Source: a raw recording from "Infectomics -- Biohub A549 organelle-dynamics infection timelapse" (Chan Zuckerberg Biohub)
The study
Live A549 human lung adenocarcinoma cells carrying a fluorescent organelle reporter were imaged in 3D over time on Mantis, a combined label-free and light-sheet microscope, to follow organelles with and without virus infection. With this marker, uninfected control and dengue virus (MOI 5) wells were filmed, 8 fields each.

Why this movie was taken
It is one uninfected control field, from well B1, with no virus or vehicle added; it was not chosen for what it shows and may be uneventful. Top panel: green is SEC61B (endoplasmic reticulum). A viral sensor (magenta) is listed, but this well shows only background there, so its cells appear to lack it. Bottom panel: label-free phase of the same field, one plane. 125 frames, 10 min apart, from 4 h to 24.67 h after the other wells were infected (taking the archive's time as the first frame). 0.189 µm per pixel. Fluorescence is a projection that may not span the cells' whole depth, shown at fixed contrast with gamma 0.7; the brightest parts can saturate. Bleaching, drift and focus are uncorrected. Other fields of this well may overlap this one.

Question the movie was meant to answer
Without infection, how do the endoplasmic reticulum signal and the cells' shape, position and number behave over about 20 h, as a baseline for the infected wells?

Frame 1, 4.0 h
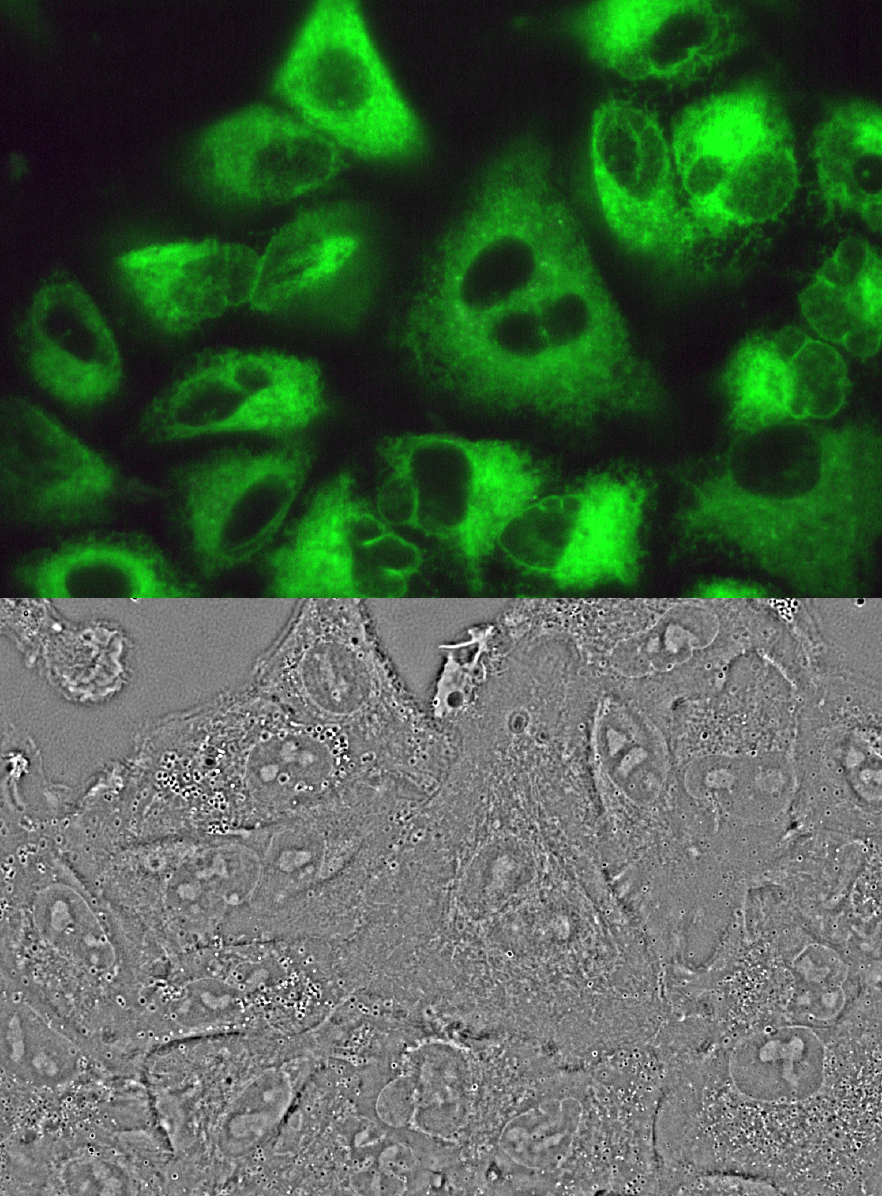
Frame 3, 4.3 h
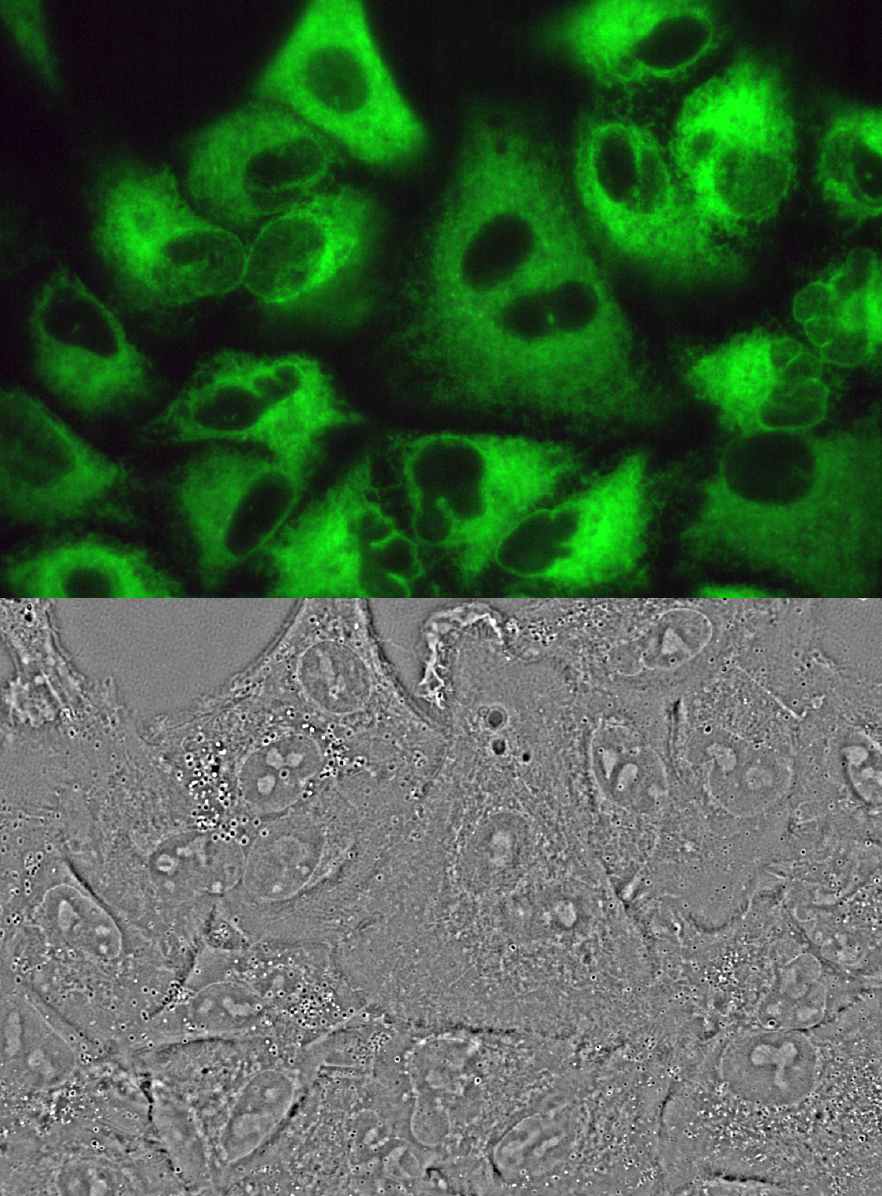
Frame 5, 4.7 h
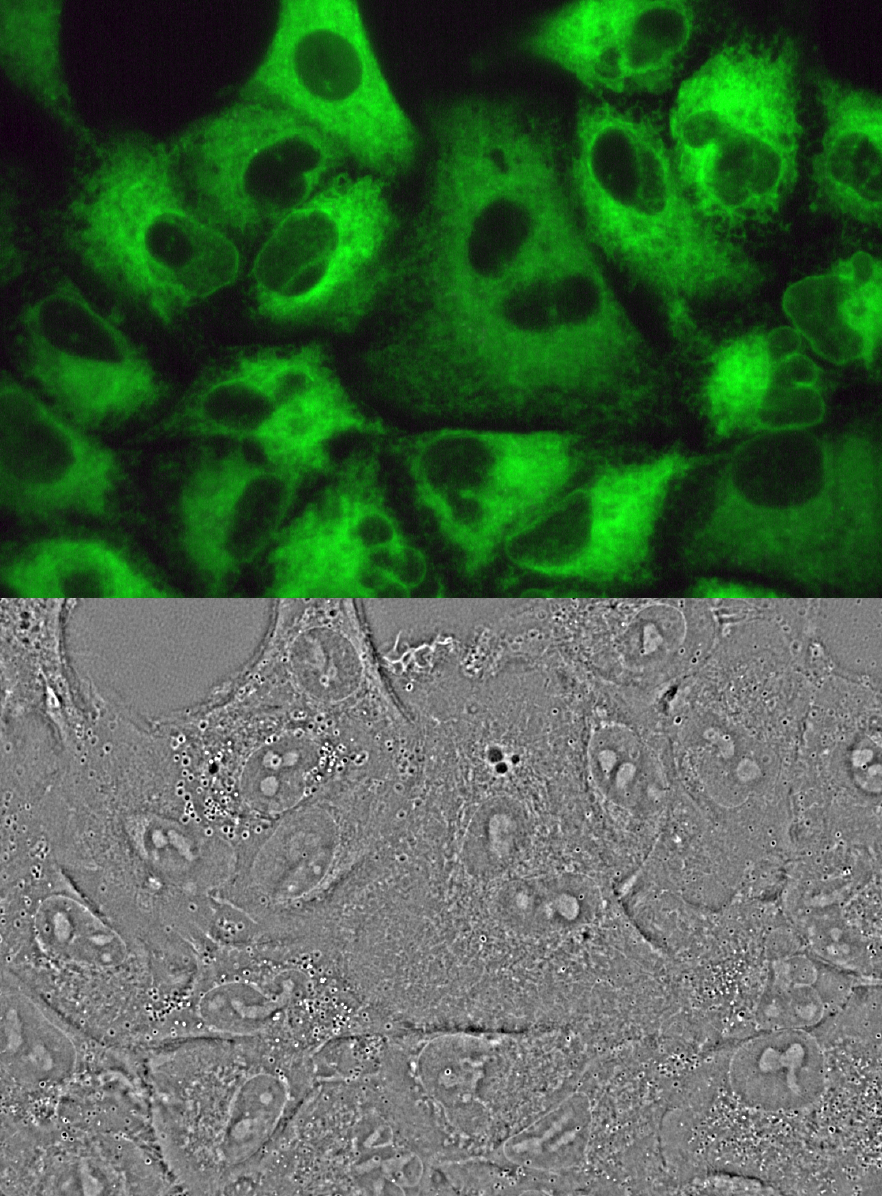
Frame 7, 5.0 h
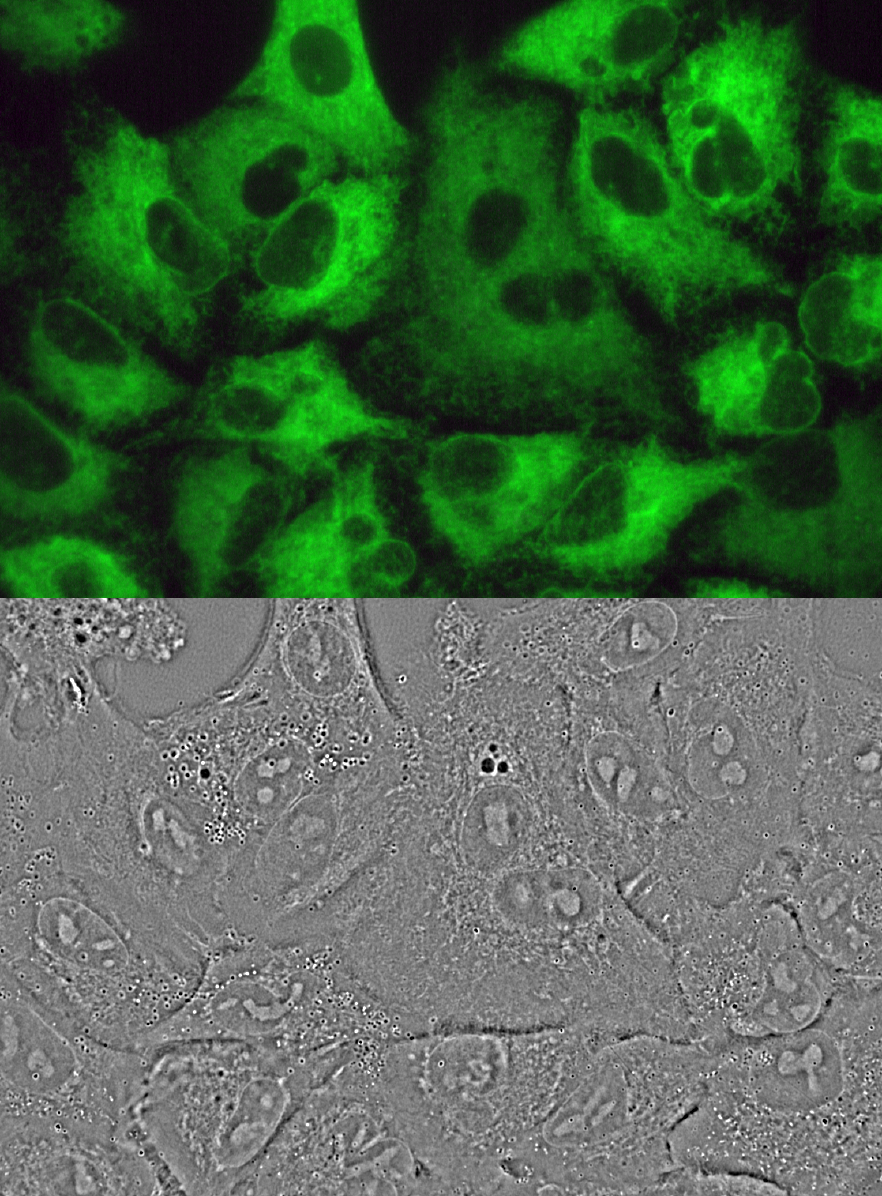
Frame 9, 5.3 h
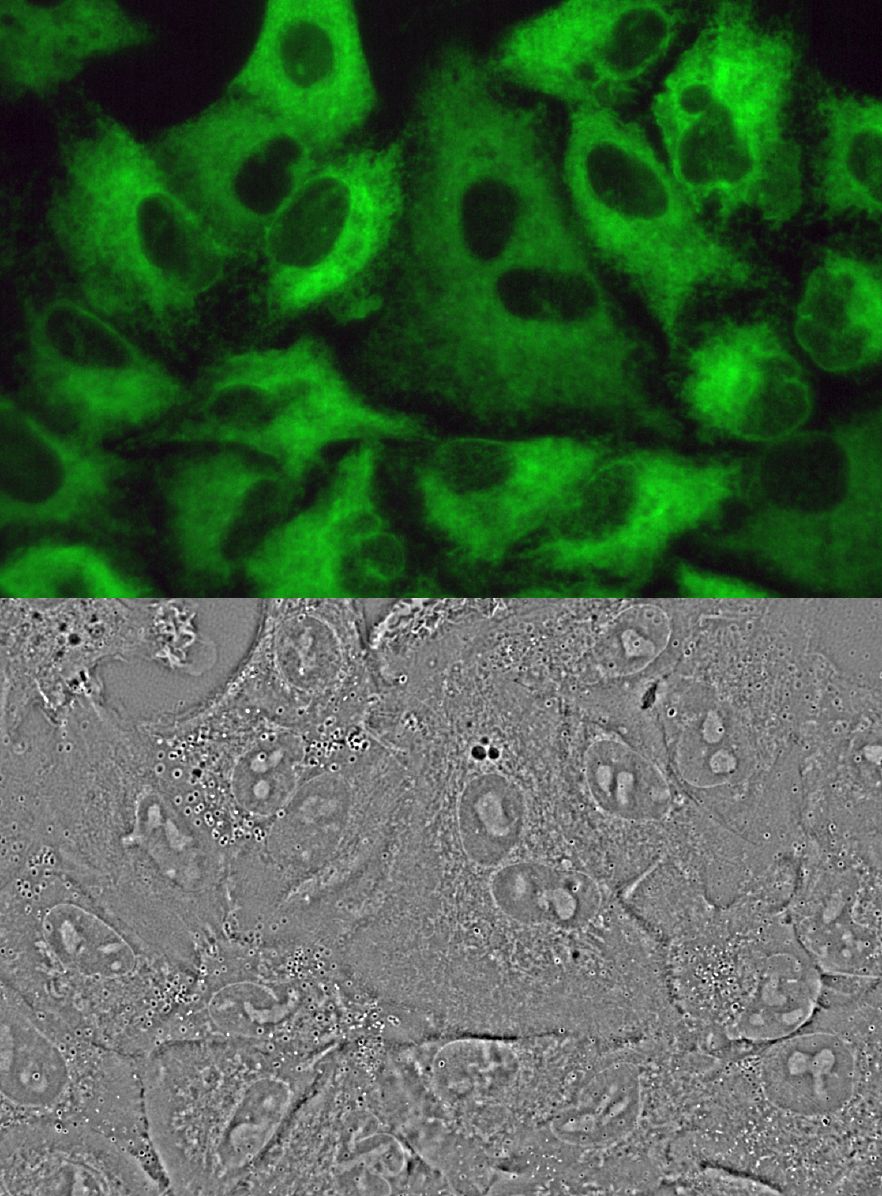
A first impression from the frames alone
A nuclear partition shrinks to a short internal SEC61B spur that persists about 10 h and turns with the nucleus. At 4.0 h a SEC61B line seems to split this nucleus in two. By 5.3-6.0 h the outline is one smooth oval, but a short line or dot remains deep inside. It is still visible at 8.0, 9.8, 11.0 and 12.8 h and faint at 14.5 h, while the nucleus turns from crosswise to upright. The spur runs roughly across the nucleus both before and after the turn, so it probably belongs to the nucleus and is not ER passing above it. Inference: a fold is remodelled into a narrow envelope invagination (nucleoplasmic reticulum), which is known from other cells, though its formation is rarely followed live. A nearly resolved cleft between two lobes is an alternative.

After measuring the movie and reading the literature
A nuclear membrane spur turns with its nucleus
In an uninfected lung cancer cell, a 2 µm spur of nuclear-membrane marker keeps the same place inside one nucleus for most of a 20-hour film and turns with it through about 100 degrees, which fits a stable inward fold or tube of the nuclear membrane, a structure already known.

Not shown: that a partition shrank into the spur. Also untested, for want of a z-stack and of lamin or chromatin markers: the spur's depth and membrane structure, and any cause.

Nuclei of many cultured and tumour cells carry inward folds and tubes of the envelope. SEC61B labels the ER and the envelope continuous with it, so such a structure should appear as a bright spur within the dark nucleus.

In the lower nucleus of one binucleate A549 cell such a spur is real and long-lived. It is the strongest spot in the nucleus, at the same address, in 97 of 107 sharp frames up to 22.7 h; a mirror box passes the same threshold in 9 of 107 (seen). The nucleus turns by about 100°. In 60 frames the spur's direction scatters by 26.5° in the image but 8.7° relative to the nucleus, r 0.96. A synthetic round dot does not reproduce its elongation (9 of 63 against 60 of 63). Frames 1-9 alone show no correlation (n=6), and late frames have too little rotation to test it.

The gap to the nearer rim is brighter than four control paths in 86 of 99 testable frames; my earlier 48 of 48 had dropped 26 of 74 frames. I infer an envelope invagination or fold edge at the waist, at about 80%. The projection merges depths, so a groove above or below would look alike; it could not easily make free ER co-rotate for hours.

The 'partition' is where projection and focus could produce the result. The spur is already separate in frames 1-4. Midline haze falls from 0.32 to 0.08 over those frames and to about 0.03 after frame 10, while the phase outline comes into focus and the haze and size of the sister nucleus change too. Slight smoothing of the outline may be real.

Similar structures appear by eye in 3 of 3 other movies. In another uninfected well one dot, scored in 51 of 59 frames, also turns with its nucleus: SD 54.9° in the image, 9.6° relative to the nucleus. In a dengue well one spur reaching the rim lasts about 10 h by eye. These nuclei were chosen for their spots, so neither prevalence nor infection effect is known.

No paper accompanies the record and none was found. The nearest opened source, PMC9243388, already reports envelope invaginations highly stable through interphase in live imaging; others report interphase formation and live wrinkles that persist or vanish. What is left is a measured co-rotation in two nuclei, which is expected of such a structure.

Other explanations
1) For the 'shrinking partition': change of focal plane and projected ER, plus slight flattening, with the spur unchanged: about 75%. For: checks (phase outline, haze, sister nucleus enlarging together). Against: frames 3-4 are fairly sharp and still waisted, with the midline a little above the lobes. A z-stack is needed; not available.
2) Fold edge or surface groove rather than a tube, as the form of the spur: about 45%, a sub-case of the best explanation. For: at the waist; rotates with the nucleus as any envelope feature would. Against: little signal reaches the far side in 11-66.
3) Free ER passing above or below: about 5%. Against: fixed address and angle in a turning nucleus.
4) Non-membrane aggregate of reporter in the nucleus: about 8%. For: the link to the rim is weak. Against: elongated, link above all controls in 86 of 99.
5) Debris, hot pixel, fixed pattern: under 2%; it moves and turns with the nucleus.

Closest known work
Nearest: PMC9243388 (opened; review). Defines nuclear folds and type I/II nucleoplasmic reticulum, cites Fricker 1997 for long dynamic double-membrane intranuclear tubes and Broers 1999, where long-term live imaging with GFP-lamins showed double-membrane invaginations highly stable during interphase; notes them in many tumour-derived lines. Same: long persistence in interphase. Differs: lamin rather than SEC61B; no co-rotation measurement in the passages I read.
PMC5547041 (opened): NR forms in cultured cells with new lipid and lamin, and can form in interphase without mitosis. Differs: largely drug-induced, not from a shrinking fold.
PMC13650492 (opened): live lamin B1 nuclear wrinkles in MCF10A, transient at low density and persistent at high density. Differs: other cell type, folds rather than a short spur.
PMC13327547 (opened): progerin-driven envelope foci live in U2OS; describes clefts and tubes in general. Differs: induced.
PMC6929123 and PMC4852765: not opened, openings only.
Left as new: only a measured co-rotation in two A549 nuclei with an ER marker, which is expected of any envelope fold.

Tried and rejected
First tracker merged the two nuclei; replaced by a watershed guided by hand-read centres, outlines checked by eye. Frame 6 is under-segmented. The link test of a check lost 26 of 74 frames and is replaced by a check. The 'concave side' wording is dropped because both half-widths are equal. The prevalence count is not used as a rate: at z>6 its negative null gave 4/16 in main and 1/3 in B2. Spur box and expected angle were set after seeing the spur, so a check checks consistency and is not a blind test. Blurred frames 10, 14, 24, 77, 89, 102 and 123 are excluded there.

